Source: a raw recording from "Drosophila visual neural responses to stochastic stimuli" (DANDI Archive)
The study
The authors altered ion channel expression in single cell types of the Drosophila motion-detection circuit to ask how the timing of excitatory and inhibitory inputs relates to the speed tuning of direction-selective T4 (light edges) and T5 (dark edges) neurons. T4 receives excitation from Mi1 and Tm3 and inhibition from Mi4 and CT1.

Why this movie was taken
It is one of many recordings from different flies. By its label (T4T5_GC6f_Mi1) it is a genetic control: Mi1 driver, no manipulation. The optic lobe of a living female was imaged by two-photon (930 nm); T4 and T5 express GCaMP6f, brighter as calcium rises. Left: fluorescence, fixed contrast. Right: dF/F against each pixel's 25th percentile in this clip, -75.5% (black) to +988.1% (white), dim pixels damped. The clip is 0-59.69 s, the first 780 of 12762 raw frames, 4 averaged per frame (about 0.31 s; assumes 13 Hz, though the series header says 3 Hz). Frames appear already motion-corrected; black margins and jumps may remain (31 raw frames were moved back). Bleaching is uncorrected. Horizontal stripes or uniform flicker are probably stray stimulus light. Scale and stimulus times are not recorded; orientation may be rotated or mirrored. The clip was not chosen for content and may be uneventful.

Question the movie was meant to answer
When and where, if at all, does T4/T5 calcium fluorescence change during a visual-stimulus session in a control fly?

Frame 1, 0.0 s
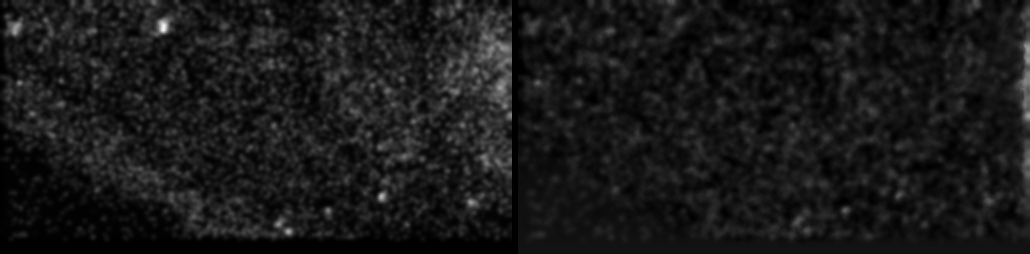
T4 and T5 neurons are the first direction-selective cells in the fly's motion pathway. From other work, T4 dendrites in the medulla compare excitation from Mi1 and Tm3 with spatially offset inhibition from Mi4 and CT1, while T5 reads dark edges in the lobula. Both send axons to the lobula plate, where four layers each carry one preferred direction. When motion in that direction depolarises a cell, calcium enters through voltage-gated channels, binds GCaMP6f and raises its fluorescence. This fly carries the Mi1 driver without a channel manipulation, so input timing should be near normal, and its responses are the reference for flies in which Mi1 has been altered.

At this moment the population appears to be near rest. GCaMP6f gives only a dim, grainy signal across the neuropil, slightly stronger in a band along its sloping border and on the side opposite the unlabelled area, and the dF/F map shows no coherent patch of active terminals. The few bright spots in raw fluorescence stand out little in dF/F, so they probably reflect dense indicator or steady brightness rather than calcium transients. The strip at the map's extreme edge is more likely a registration effect than activity. I cannot assign layers from this frame.

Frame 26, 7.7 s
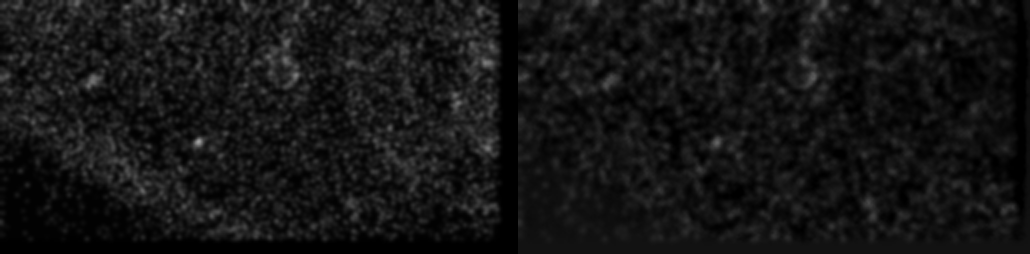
T4 and T5 stay near rest for most of these eight seconds, after a small, brief rise along the sloping border band in the first one. Band dF/F reaches up to about 80% by 0.3 s along its whole length and has gone by about 2.5 s. Another Mi1 control fly shows the same rise at the start of its recording, so the cells are probably responding to the scan or the stimulus coming on; I can't tell which.

Later changes look like brain tissue moving through the focal plane. By 7.7 s the bright punctum near the upper margin has gone and the one near the far edge has faded, while two other puncta and a small ring appear deeper in the neuropil. Those two puncta also showed at 1.5-2.2 s and 3.7 s, and the original set returned in between. Separate terminals firing would be unlikely to swap as a group like this.

The ring could be a neurite in cross-section or a cell body with GCaMP6f excluded from its nucleus. Its modest dF/F rise could reflect structure entering focus. My earlier description of the spots as steady needs qualifying: their apparent brightness varies, probably with focus.

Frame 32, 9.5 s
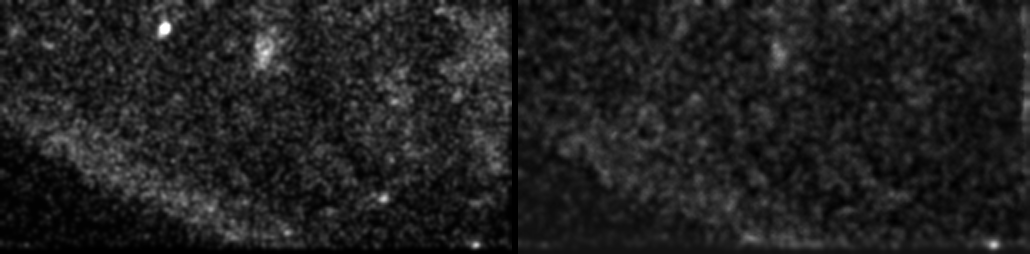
T4/T5 calcium probably begins to rise as the fly's visual field grows brighter. From about 8.6-9.2 s even the unlabelled area beside the neuropil lightens, and since no GCaMP6f is expressed there, this is probably stray light from a brightening stimulus screen.

Over the same second, the middle and lower end of the sloping border band strengthen to about 100-120% dF/F by 9.5 s, and a fuzzy patch deeper in the neuropil near the former ring brightens too. Graded brightening of clusters is what calcium entry into neighbouring terminals or dendrites would produce. The upper-margin punctum, back at full strength by 8.3 s, stays bright throughout, so depth changes little after that. Another Mi1 control fly brightens along a similar border band and in its deeper neuropil at the same moment, which favours a visual response over tissue movement.

Some movement remains: the punctum near the far edge fades by 9.5 s, and the new spot at the lower edge is probably tissue shifting into view as the registration margin closes.

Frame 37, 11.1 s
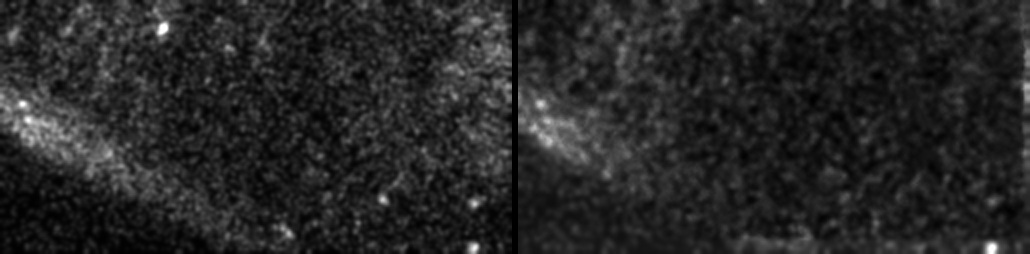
T4/T5 calcium rises strongly in neurites at the outer end of the sloping border band, so the active zone has moved along the band away from its lower end, where the rise began. Outer-end dF/F climbs from about 70% at 9.5 s to 390% at 11.1 s, when small puncta stand out, while the lower end falls from about 110% to 65%. The stimulus screen is probably still brightening, since stray light keeps rising over unlabelled tissue. An edge crossing the eye could recruit neighbouring columns in turn like this, and a bright one should drive T4, whose dendrites lie in the innermost medulla layer (PMC5582866). The band may be that layer, but I can't confirm it yet.

The earlier fuzzy patch fades over roughly a second, as calcium clearance would allow. The upper-margin punctum stays bright and the registered field does not shift from 9.8 s, so tilting is a weaker explanation than calcium. Thin oblique processes that appear by 10.5 s and change shape by 11.1 s may be axons or slight movement. Another Mi1 control fly shows the same shift toward the outer end at this time.

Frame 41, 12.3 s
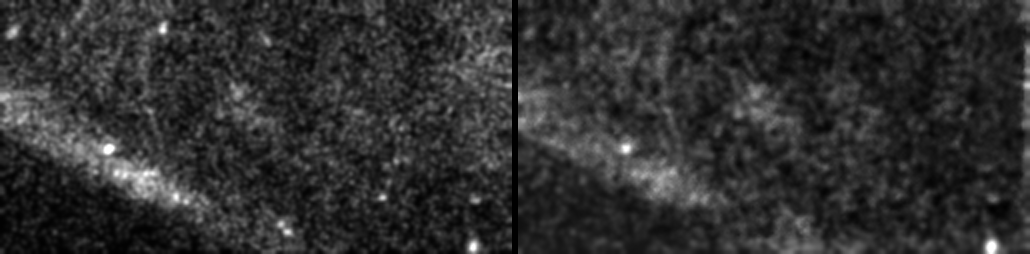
Calcium is probably rising in successive T4 or T5 neurites along the sloping border, as expected if a visual edge recruits retinotopically arranged columns in turn. The outer end peaks at 11.7 s, the active zone spreads inward by 12.0 s, and by 12.3 s it is strongest mid-band, where a punctum flares while the outer end fades. Stray light is still rising, so the edge is probably a bright one, which would favour T4.

A second patch appears deeper in the neuropil at 11.7 s and travels toward the upper margin by 12.3 s, opposite to the band's shift. Another Mi1 control fly shows the same inward shift and the same deeper sweep at this time. From other work, the second optic chiasm inverts the anteroposterior axis between medulla and lobula (PMC6797552), so one stimulus could drive opposed waves in two neuropils; I can't confirm which neuropils these are.

The upper-margin punctum and lower-edge spots largely hold position, which favours calcium over tilting. A thin process that appears between the band and the upper margin by 12.3 s could be an axon carrying the response or a slight focus shift.

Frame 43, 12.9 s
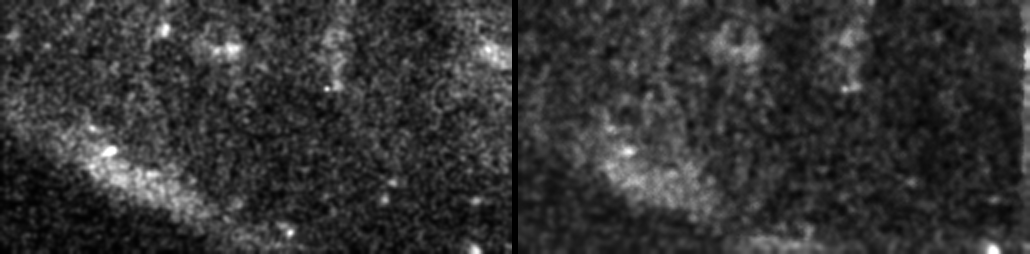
Calcium probably stays high in the middle of the border band while activity spreads to T4/T5 processes deeper in the neuropil. The active zone broadens at 12.6 s and remains mid-band at 12.9 s, although the outer end keeps fading. The dF/F map also shows a rise farther along the border at the lower edge. My steadily advancing wave along the band was therefore too simple: its peak has stalled, perhaps because neighbouring neurites' responses overlap and GCaMP6f decays slowly.

The deeper patch fits successive recruitment better: it shifts stepwise toward the upper margin and brightens by 12.9 s. A second patch emerges beside it at 12.6 s, then becomes an elongated cluster with small puncta, and a third brightens near the far edge. These may be dendrites or terminals served by neighbouring columns, or parts of different layers; I can't tell which. The upper-margin punctum holds steady, arguing against a large focus shift, but local tissue movement could still contribute.

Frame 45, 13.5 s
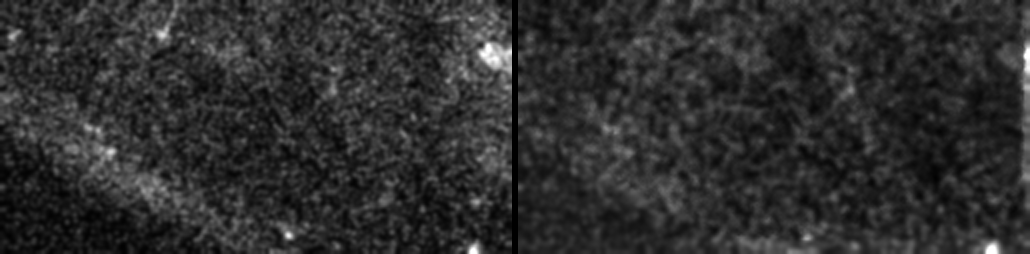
T4/T5 calcium falls quickly as whatever drove the border band and the deeper patches stops or moves on. Mid-band dF/F drops from about 430% at 12.9 s to 310% at 13.2 s and 180% at 13.5 s, and the deeper clusters weaken with it. Part of what remains is stray light, which by now lifts unlabelled tissue too, as if the screen has almost reached its full brightness. A steady bright field would give T4 little moving edge to respond to. Once depolarisation ends, voltage-gated entry would stop, pumps and buffers would clear calcium, and GCaMP6f would release it; a fall of more than half in 0.6 s suits that indicator. My earlier suggestion that slow GCaMP6f decay explained the stalled mid-band peak is therefore weaker, and continued input seems likelier.

The punctum within the band stays bright at 13.2 s before dimming, perhaps because that neurite holds calcium longer or is densely labelled. The upper-margin punctum also persists at 13.2 s while the band fades, favouring calcium decay. By 13.5 s, however, it dims, a thin process appears attached to it, and the far-edge structure has brightened, so a focus shift probably contributes to the later loss.

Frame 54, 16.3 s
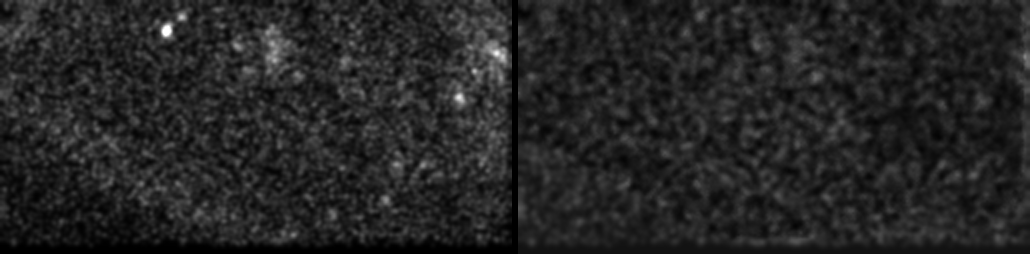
T4 and T5 return to low calcium and stay there, although the visual field probably remains bright. The border band's fall ends by about 14.5 s and its brightness then holds. The dF/F of about 60% that remains is spread evenly through the neuropil and matches an added glow in unlabelled tissue, so it is stray screen light and not held calcium. The band looks faint mainly because this light reduces its contrast. The cells therefore seem to respond while the screen brightens and not to steady brightness, as expected of edge detectors.

The change at 16.0-16.3 s looks like tissue movement. The upper-margin punctum sharpens, a fuzzy patch appears deeper in the neuropil and a new punctum near the far edge, while the far-edge structure fades and the lower-edge spots disappear. The patch barely registers in dF/F, so I would not call it calcium entry. The lower-edge spots vanish as the registration margin widens there, so they may simply have left the field.

The upper-margin punctum was also bright during the 11-13 s episode. Its return without a bright band modestly supports calcium, rather than depth alone, as the earlier cause.

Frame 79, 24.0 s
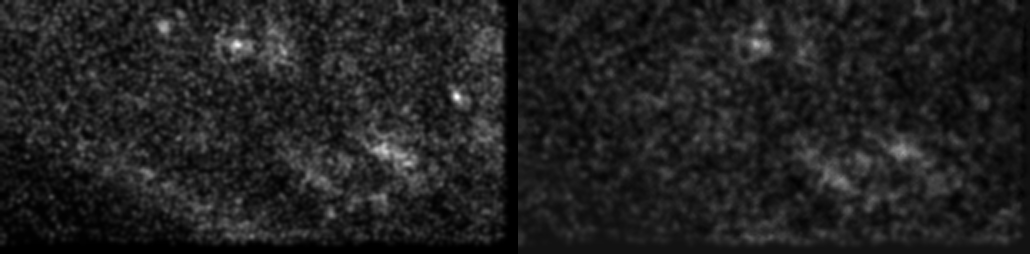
Groups of T4/T5 neurites become active as the visual field probably darkens again. Stray light stays high until about 20.6 s and then falls, reaching half by 24.0 s. A small group at the upper margin brightens first, at 21.5-22.5 s. By 24.0 s two neighbouring patches, elongated and grainy, have brightened between the border band and the far edge, along with a cluster near the upper margin, all with raised dF/F.

The border band barely joins in, although it responded strongly when light was rising. That split suggests dark-edge activity in T5 at the deeper sites and T4 dendrites in the band, which would then be the innermost medulla layer. The deeper neuropil, which took part in both phases, could be lobula plate, where T4 and T5 axons both end. Another Mi1 control fly also activates deeper neuropil now and leaves its band nearly silent.

The tissue moves too. Puncta appear in a shifted plane at 16.6-18.5 s under steady light, and at 24.0 s the lower-edge spots are lost and the upper-margin punctum dims, so structure entering focus may add to the patches.

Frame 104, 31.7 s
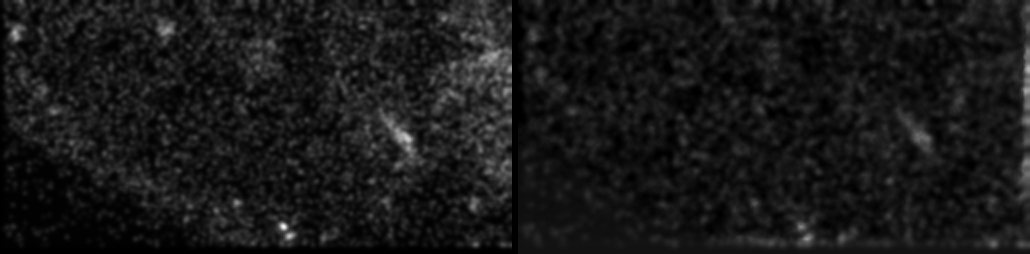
T4/T5 activity passes from the two patches to neurites nearer the upper margin and then ends, as successive columns would respond to a dark edge. The patches fade by 24.6 s while the upper-margin cluster strengthens through 24.3-24.9 s and has largely gone by 25.5 s. Stray light reaches its low level at about the same time. Another Mi1 control fly shows a sweep in this direction, so calcium entry is likelier than a focus shift, although the tissue also moves here and the far-edge punctum dims.

By 26.5-27.7 s the brain settles at another position, bringing brighter neuropil in along the far edge; the strong dF/F there is only a registration strip. An oblique process between the border band and far edge brightens at 28.6-28.9 s, weakens by about 29.8 s and is strongest at 30.8-31.7 s, with a modest dF/F rise. The lower-edge pair and the puncta on the opposite side stay visible, which favours local calcium entry, though a thin process could slip through focus. Stray light is low and steady and the other control shows nothing matching, so a visual cause is doubtful.

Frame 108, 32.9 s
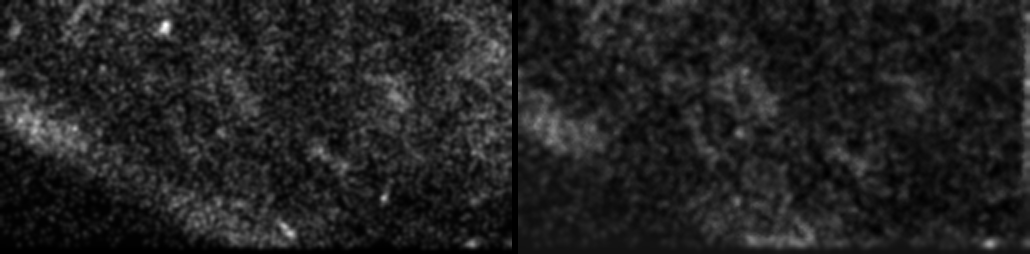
T4/T5 calcium rises along the sloping border again, and stray light over unlabelled tissue starts to rise with it, so the visual field is probably brightening a second time. Outer-end dF/F climbs from about 40% at 32.3 s to 110% at 32.6 s and 250% at 32.9 s. A weaker increase follows at the band's lower end, and a broad patch deeper in the neuropil also gains dF/F. Build-up over about 0.6 s suits shared depolarisation of many neurites, each adding calcium-bound GCaMP6f. That the band responds to rising light, as at 9-13 s, and was nearly silent while light fell fits T4 dendrites. A short oblique cluster near the centre appears by 32.6 s and has already weakened by 32.9 s, so the groups do not peak together.

The upper-margin punctum is brighter again, the lower-edge pair changes shape and the far-edge punctum dims, so depth also changes a little, but other control flies brighten at the same moment. The earlier oblique process is lost within 0.6 s, as the light begins to rise, and either calcium clearance or movement could explain that. An inward shift of the band's peak next would favour retinotopic recruitment.

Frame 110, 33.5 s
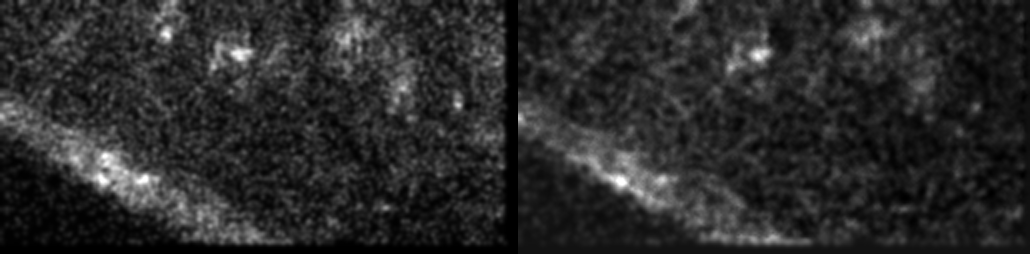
T4/T5 calcium is probably rising in successive neurites along the border band, as I expected if a moving visual edge recruits columns in turn. The strongest dF/F lies inside the outer end by 33.2 s and reaches mid-band by 33.5 s, at about 410%, where puncta flare on a bright band. The outer end stays active at about 250%, so the responses overlap. About 1.2 s passes between the first strengthening and the mid-band flare, roughly half the time taken in the first episode, so the band is swept faster or more nearly together. Stray light is still climbing, which fits a bright edge and T4.

In the deeper neuropil, broad patches form near the upper margin at 33.2 s and brighten by 33.5 s, while a compact cluster flares beside them with strong dF/F. These are perhaps terminals of a few columns. Another Mi1 control fly shows similar compact clusters at 33.5 s.

Depth still changes: the lower-edge pair vanishes and the far-edge punctum returns. Yet the upper-margin punctum remains visible, and the match in time with another fly makes calcium likelier than tilt alone.

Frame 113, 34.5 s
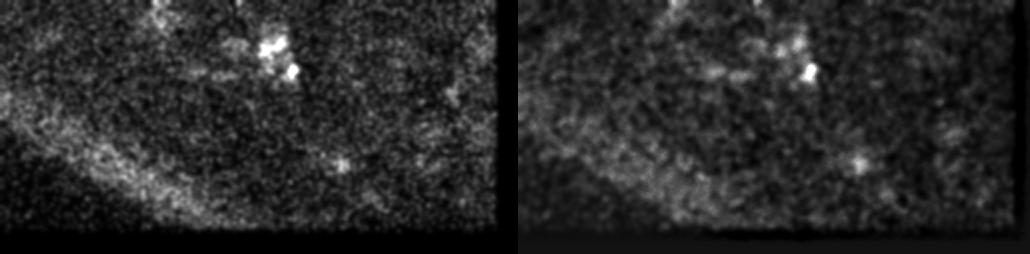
T4/T5 calcium peaks along almost the whole border band at 33.8 s and then declines. Mid-band dF/F reaches about 530% while the outer and lower ends peak with it, so the inward shift has become a nearly joint peak. It falls to about 390% by 34.2 s and 270% by 34.5 s while stray light keeps rising, so the fall is in the cells and not in the light.

In the deeper neuropil a patch at 33.8 s lies farther from the upper margin, and a compact spot has moved well toward the lower edge by 34.5 s. This reverses the sweep at 11.7-12.9 s. Another Mi1 control fly shows the same reversed sweep at the same speed, so successive columns responding to an edge moving the other way is likelier than a neurite sliding through focus.

The compact cluster near the upper margin is bright at 33.8 s and nearly gone at 34.2 s. GCaMP-type indicators fall at about 1-5 per second at 20 °C (PMC5138832), so movement probably helps remove it. Several intense puncta then appear within one frame at 34.5 s, together with a registration shift, so a focus change probably brings other neurites into view.

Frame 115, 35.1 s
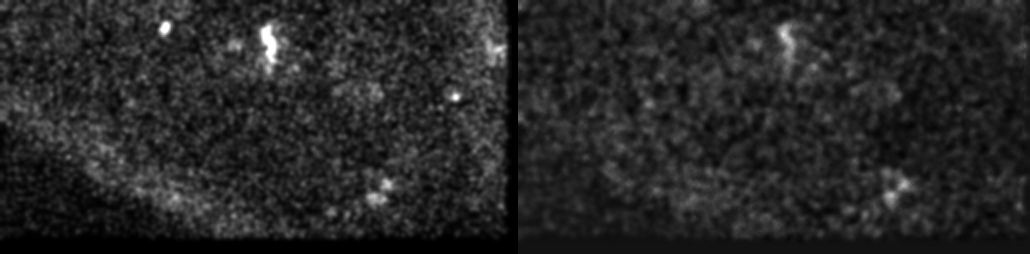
T4/T5 calcium continues to fall along the border band, to about 110-130% dF/F by 35.1 s. Much of that remainder is stray light, which also lifts unlabelled tissue, so calcium itself is close to rest. The decline began before the sharp landmarks returned, so calcium clearance is likely, though this latest loss coincides with a change in depth.

The deeper spot continues to the lower edge, where a pair of puncta stands by 35.1 s. Another Mi1 control fly's deeper activity reaches the same edge at the same time, so this is probably the end of a sweep through successive columns.

The intense puncta seen at 34.5 s probably belong to connected neurites. At 34.8 s fine processes join the cluster from the border side, suggesting branches of an arbor in the plane. By 35.1 s those branches and the outlying punctum are gone, leaving a short kinked neurite. That replacement within 0.3 s, while the upper-margin punctum sharpens with almost no dF/F, favours tissue movement over calcium clearance, although the arbor may also be active.

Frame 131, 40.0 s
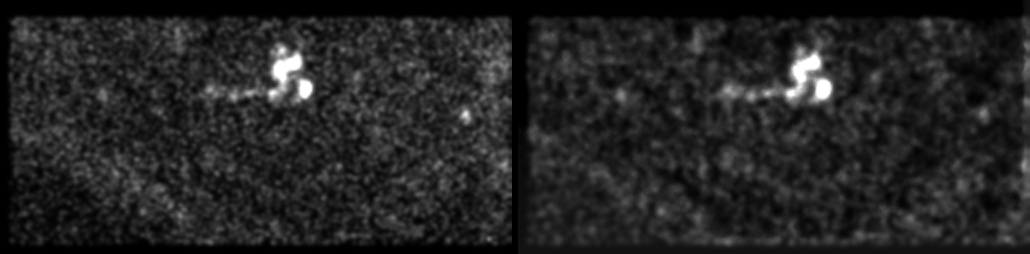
T4 and T5 show only a local calcium response over these five seconds, and then a change in depth probably brings one strongly labelled arbor into the plane. The border band's calcium reaches rest by about 36 s; the even dF/F that remains across the field is stray light, which levels off near 37 s. At that point neurites at the upper margin brighten, from 36.9 s to about 38.2 s. Two other Mi1 control flies respond locally at 36.6-38 s, so this is probably a last visually driven group.

The kinked neurite fades by 36.0 s and partly returns by 37.5-38.5 s. At 39.1 s a branched process with a thin side branch toward the border replaces it, and by 40.0 s this has become several intense swellings joined to a beaded neurite. Such swellings could be presynaptic varicosities, but the cell type is uncertain. The arrangement resembles the branches at 34.8 s, so the same arbor has probably returned.

Its huge dF/F cannot by itself show calcium entry, because this location was usually dark. The light is steady, the upper-margin punctum disappears and the far-edge punctum shifts and dims, favouring tissue movement. Calcium entry may still add to the brightening.

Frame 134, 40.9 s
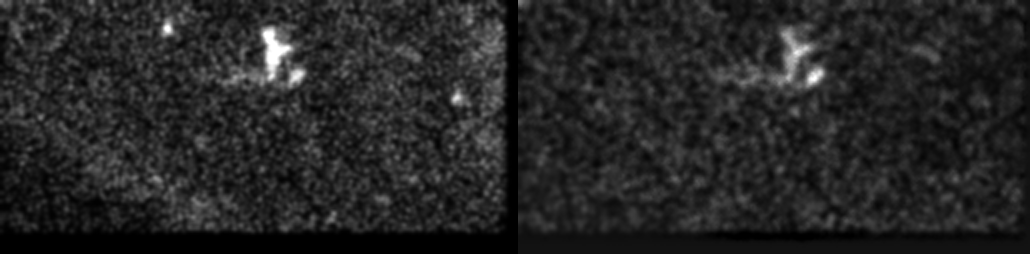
The brain probably moves through the focal plane again, so the view passes through successive levels of one strongly labelled T4/T5 arbor. Its swellings join into a loop at 40.3 s, become a knot of puncta at 40.6 s and give way to a forked process with one separate swelling at 40.9 s. The beaded neurite toward the border is lost at 40.6 s and faintly back 0.3 s later. Calcium binding to GCaMP6f would change the brightness of a fixed shape, not remodel it this fast. The upper-margin punctum reappears at 40.9 s with almost no dF/F, and the far-edge punctum briefly becomes a streak before rounding up again, which also favours depth change.

The fork's dF/F is much weaker than that of the earlier swellings, although raw display saturation hides much of this. Calcium clearance could contribute, but I can't separate it from tissue movement. The border band stays near rest, so no shared visual response is evident.

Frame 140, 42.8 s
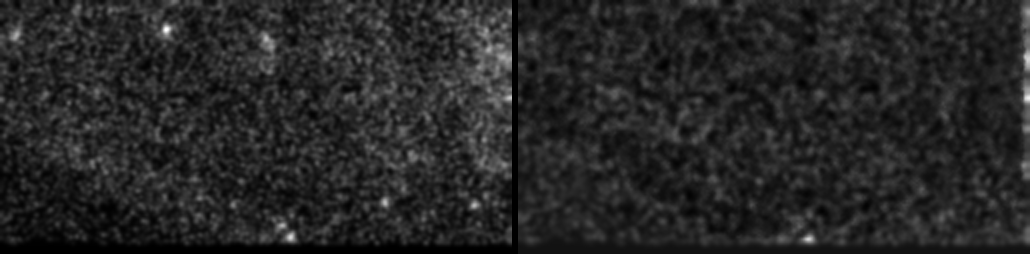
The brain probably drifts back toward a depth and position like that at 26.5-31.7 s, carrying the strongly labelled arbor out of the plane. The arbor loses its fork and separate swelling by 41.2 s, shortens toward the upper margin through 42.2 s, is a single punctum at 42.5 s and leaves only a faint trace at 42.8 s. An oblique neurite sliding through focus would shrink this way. Calcium clearance could contribute, because on a saturated display a general fade also strips weak branches first and leaves the brightest core, and dF/F falls gradually too.

Other structures change together, however: the far-edge punctum is lost by 41.8 s, neuropil along that edge brightens, and the lower-edge spots return as the registration margin narrows. The upper-margin punctum dims briefly but persists. The border band stays near rest in dF/F, so T4 and T5 show no shared visual response.

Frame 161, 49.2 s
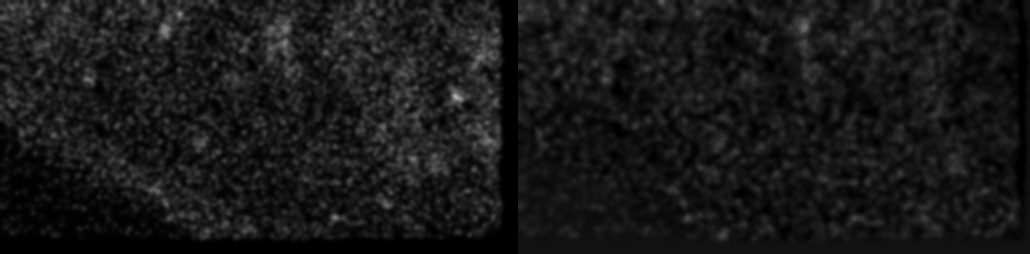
T4/T5 calcium probably rises in successive groups of deeper neurites as the visual field darkens again, after a quiet spell to 44.9 s. Stray light falls from about 45 s and is at half by 46.9 s. Grainy patches brighten near the upper margin at 45.2-45.8 s, lie between the border band and far edge by 46.2-46.5 s, and shift toward the lower edge by 46.8-47.1 s before fading. The sweep at 24.0-24.9 s ran the opposite way, so the dark edge may have reversed direction. Another Mi1 control fly sweeps toward the same edge now.

The border band stays near rest through this sweep, as it did at 24.0 s. Strong responses to rising light and almost none to falling light fit T4 dendrites in the band, with T5 terminals among the deeper groups. The upper-margin punctum stays bright and the field does not shift until 47.7 s, which favours calcium entry.

The later change is less clear. At 47.7-48.3 s a compact cluster flares where the strongly labelled arbor left its last trace, and the band's lower end gains weak dF/F. The far-edge punctum returns as the registration margin widens, so the cluster may be the arbor re-entering focus. Both fade by 49.2 s.

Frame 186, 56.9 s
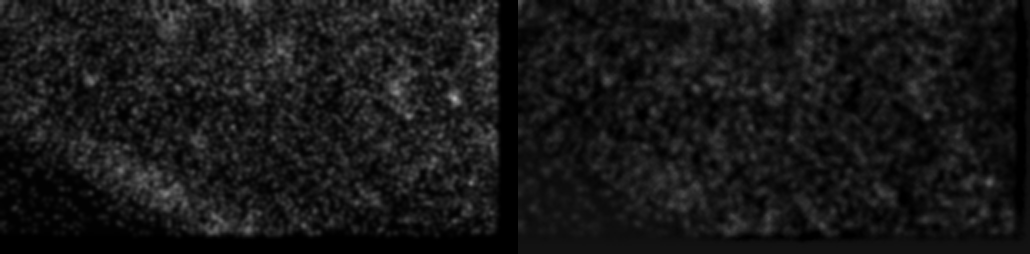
T4 and T5 show no broad calcium response until 56.6-56.9 s, when neurites at the lower end and middle of the border band begin to brighten. Lower-end dF/F rises to about 85% at 56.6 s and mid-band to about 60% at 56.9 s, while the band was still flat at 55.7 s. Stray light has been low since about 50 s and begins to climb again at about 57 s, so this is probably the start of another response to a brightening field. It begins in the same part of the band as at 8.6-9.5 s. The upper-margin punctum has almost gone, so the band can brighten without that depth landmark, though tissue movement may contribute.

By 50.5 s the brain has returned to a position like that at 26.5-31.7 s: the upper-margin punctum sharpens and a very bright punctum enters at the lower edge. Its strong dF/F probably reflects a usually masked margin, since it vanishes when that margin widens by 55.1 s.

An oblique process between the band and far edge brightens at 51.7 s, narrows to a short rod by 52.9 s and is faint at 54.5 s. Similar activity appeared at 28.6-31.7 s, again in low, steady light and at this tissue position. Repeated depth therefore explains it at least as well as calcium.

